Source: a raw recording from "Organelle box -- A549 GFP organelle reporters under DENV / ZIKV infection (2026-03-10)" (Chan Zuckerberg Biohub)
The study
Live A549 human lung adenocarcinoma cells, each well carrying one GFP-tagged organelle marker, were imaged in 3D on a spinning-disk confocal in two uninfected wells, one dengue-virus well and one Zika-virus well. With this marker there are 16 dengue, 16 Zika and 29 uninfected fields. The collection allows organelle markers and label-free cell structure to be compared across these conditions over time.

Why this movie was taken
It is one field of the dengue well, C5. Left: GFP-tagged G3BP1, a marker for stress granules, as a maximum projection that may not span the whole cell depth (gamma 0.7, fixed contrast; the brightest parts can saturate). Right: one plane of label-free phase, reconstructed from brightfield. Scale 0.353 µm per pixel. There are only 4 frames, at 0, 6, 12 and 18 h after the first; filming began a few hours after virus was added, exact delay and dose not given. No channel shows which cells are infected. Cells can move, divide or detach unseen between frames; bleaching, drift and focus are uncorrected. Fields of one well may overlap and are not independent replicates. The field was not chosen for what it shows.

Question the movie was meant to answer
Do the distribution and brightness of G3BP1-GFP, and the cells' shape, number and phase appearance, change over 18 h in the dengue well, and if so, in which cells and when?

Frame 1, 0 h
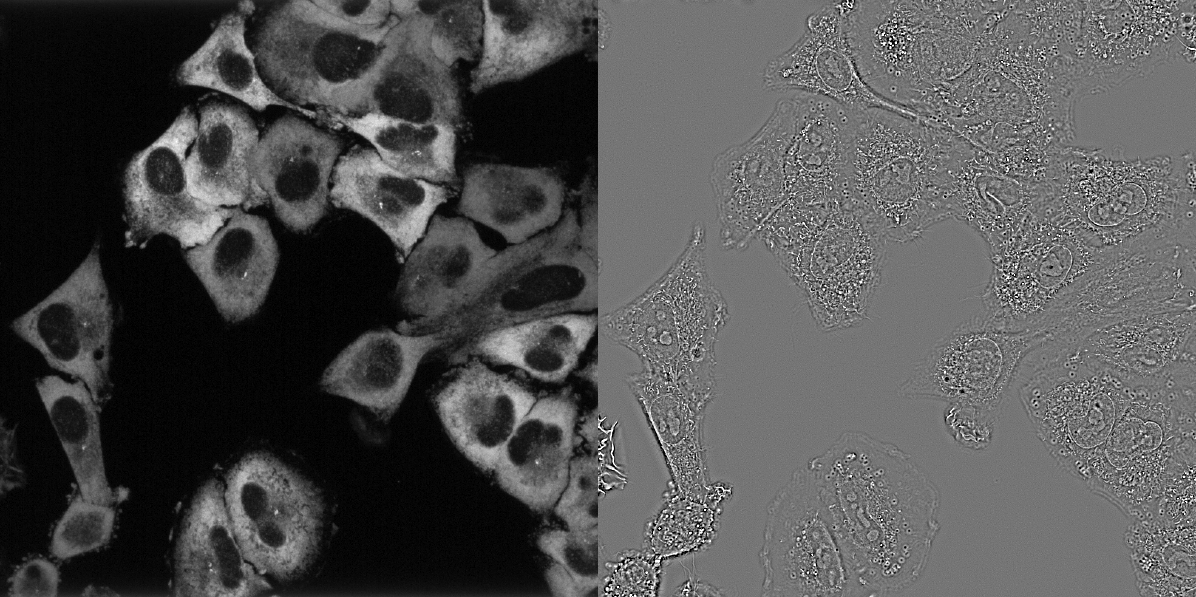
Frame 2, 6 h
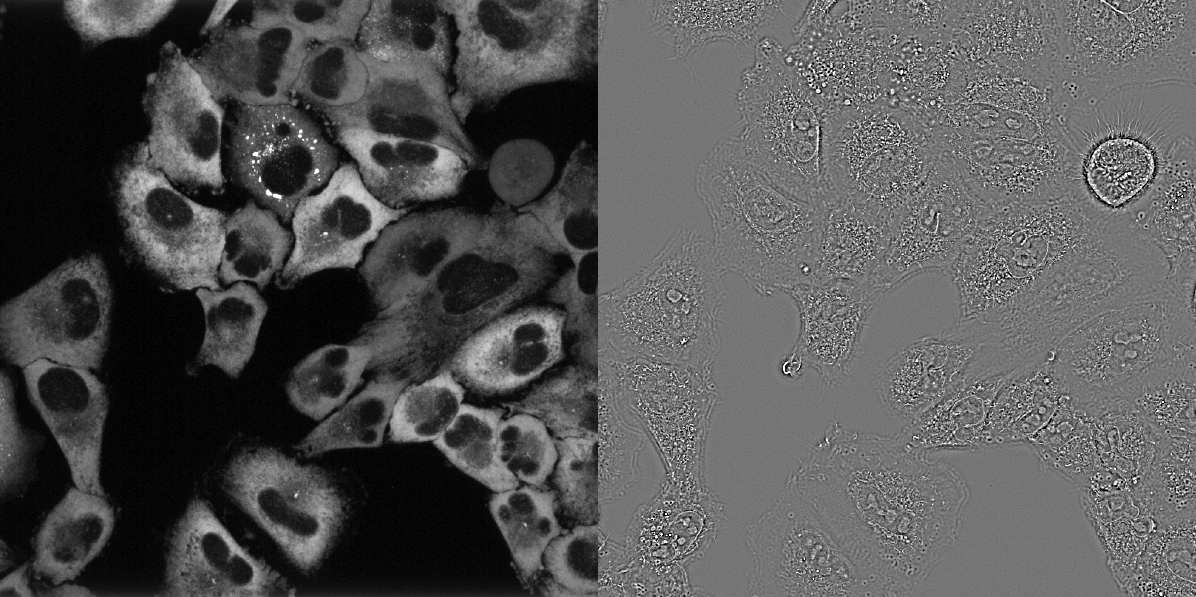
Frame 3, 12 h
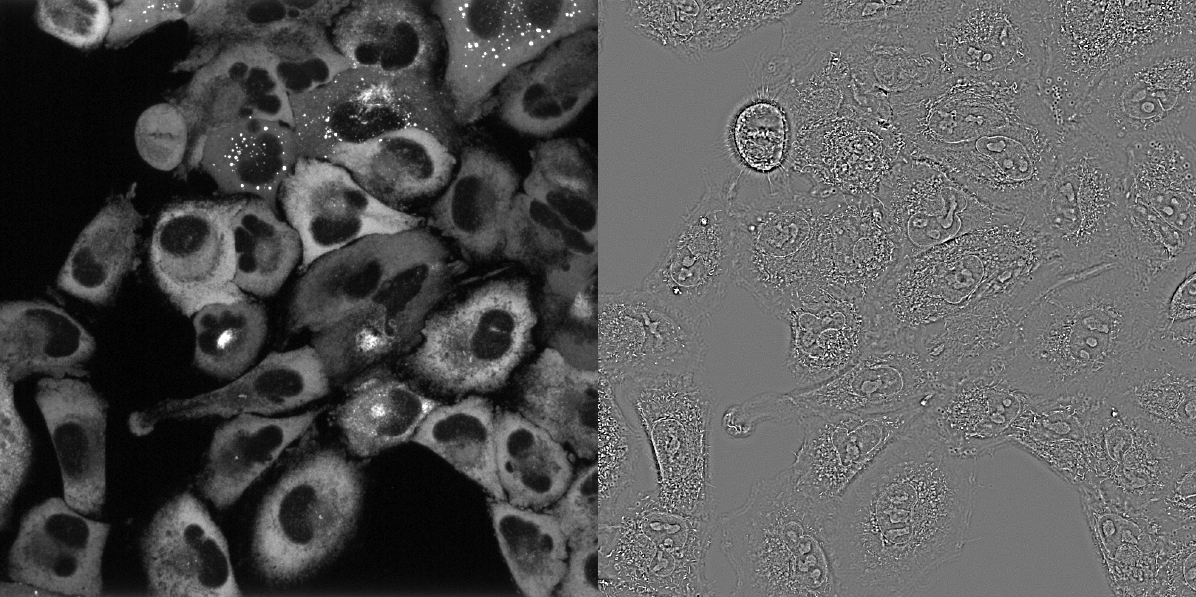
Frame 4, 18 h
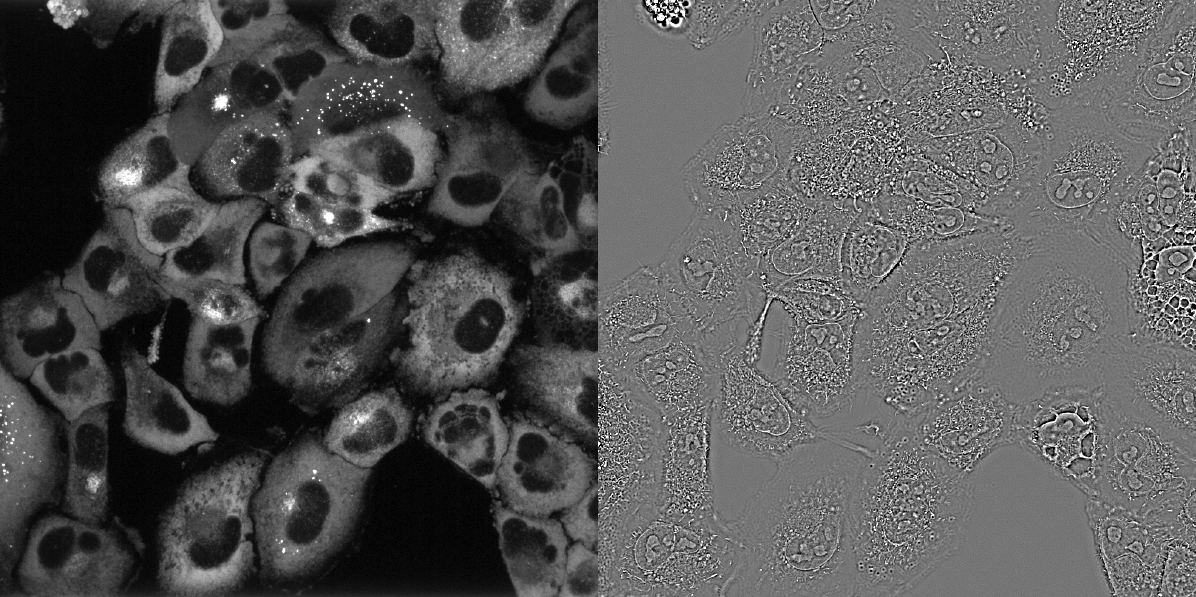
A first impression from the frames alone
Stress-like granules last for hours, change form and then give G3BP1 back. The best-tracked cell has about thirty or more granules and large clumps at 6 h, rounder scattered granules at 12 h and fewer fine specks with brighter cytoplasm at 18 h. The clumps disappear before the smaller granules. The top-right cell makes a similar bright-granule to fine-speck change from 12 to 18 h. This fits reversible condensation during recovery or virus suppression of granules. Alternatively granules oscillate many times between frames, so the apparent long persistence may be sampling.

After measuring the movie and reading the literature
Stress-like granules fade in some virus-well cells
In a dish given dengue virus, bright stress-granule-like G3BP1 spots faded or vanished within six hours in three of six hand-picked lung cells, while the other three kept or gained theirs.

First, what could not be tested. There is one projection every 6 h, no full stack, no infection marker and no translation readout, so neither the cause of granule loss nor continuous persistence can be shown. The mass-balance test that could be run did not support 'gives G3BP1 back'.

What is seen. G3BP1 normally fills the cytoplasm and condenses into granules when translation initiation stalls. One upper-island cell, recognised in 4 of 4 frames by a dark body beside its nucleus, is smooth at 0 h, has 39 spots with large clumps at 6 h, 28 rounder spots at 12 h and 17 at 18 h. Its granular share goes 0.2, 15.7, 13.5, 5.8%. The top-right cell falls from 8.4 to 2.6%. A cell in another field of the well goes from 10.2 to 0.1%. So 3 of 6 measured cells lost bright granules; 3 of 6 kept or gained them. They were picked by eye, so this is not a rate.

What goes against the first reading. Clumps vanish first in only one of the two named cells; in the other the largest spot grew. Faint specks do not become fewer (38 to 39; 44 to 81). Diffuse signal matches the expected return in 1 of 3 losing cells, exceeds it in one and falls 11% in the cell that cleared. Total signal drops in two cells.

Could processing produce it? Frame-wide bleaching or focus loss is unlikely: a touching neighbour gained sharp granules. A partial-depth projection could hide granules in a cell that changes height, and falling totals keep that open at about 22%. Saturation makes granule shares lower bounds. Two of the three losing cells have weaker identity.

Controls. The one uninfected field opened has no granular cells by eye; the one Zika field has some. This is association in single wells, and bystander cells form granules in another virus system.

Explanation. Real, unsynchronised dissolution or shrinkage is likely, about 70%. Candidate causes are eIF2α feedback, NS4B-VCP disassembly and RNase L remodelling; none was tested here. Oscillation between frames fits as well.

Novelty. The nearest opened paper, PMC5225315, cites few sporadically oscillating granules in dengue-infected Huh7; the original could not be opened, and no source paper exists. What is left as new is three examples in A549 beside cells that behave differently.

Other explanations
1. Repeated oscillation sampled every 6 h (about 35%, compatible with real loss). For: A's spots differ at each frame; precedent cited in PMC5225315. Against: one DENV_13 cell has a similar share in 3 of 3 frames.
2. RNase L-dependent shrinkage to small round bodies (about 20%). For: PMC7008361 shows it after poly(I:C); A's clumps become small, and faint specks persist in A and rise in B. Against: the DENV_4 cell clears to 1 spot; no marker.
3. Granules leave the projected depth, or the cell changes height, with or without synthesis (about 22%). For: total signal falls in A and the DENV_4 cell; B brightens more than granule loss predicts. Against: neighbours stay sharp, which excludes frame-wide defocus but not a change in one cell.
4. Different cell in the same place: about 5% for A, 15% for B and for the DENV_4 cell, which have no such landmark.
5. Bleaching, frame-wide focus or display: under 5%.

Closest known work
Nearest opened: PMC5225315 (passages). It states that dengue infection of Huh7 was previously found to induce few sporadically oscillating stress granules, and itself finds no eIF3B granules in infected Huh7. Same: transient granules in some dengue-infected cells. Differs: Huh7; no tracked A549 G3BP1 in the passages read.
Ruggieri 2012 (PMC3873964), the original: not in the open collection, not read.
PMC10653888 (passages): dengue-4 and Zika in A549 give PKR-dependent phospho-eIF2α after 12 h and GADD34; no granule tracking in the passages read.
PMC8857493 (passages): NS4B-VCP-NPL4 and granule disassembly; JEV/dengue granules only with VCP inhibitor.
PMC7008361 (passages): RNase L shrinks granules; poly(I:C), not dengue.
PMC13497286 (passages): live G3BP1 granules form and dissolve in MHV and SFV infection.
PMC8976915 (passages): fast-dissolving granules in uninfected bystander cells.
PMC6613768 (passages): Zika relocalises granule proteins; nothing on dissolution in the passages read.
Left as new: tracked examples in A549 with unlike neighbours.

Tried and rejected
Mass balance for 'gives G3BP1 back': near prediction in 1 of 3 cells (A), too high in B, opposite sign in the DENV_4 cell; rejected as support. Texture as a sign of resumed translation: barely changes in B (0.101, 0.089, 0.084), dropped. Whole-field spot count: 125-167 in the uninfected field and 178 in the main field before granular cells appear, so not specific. Tile granular share: uninfected maxima 0.02-0.07, so A's final 5.6-5.8% lies within that range, although the same cell was 0.2% at 0 h; tiles include cell edges.

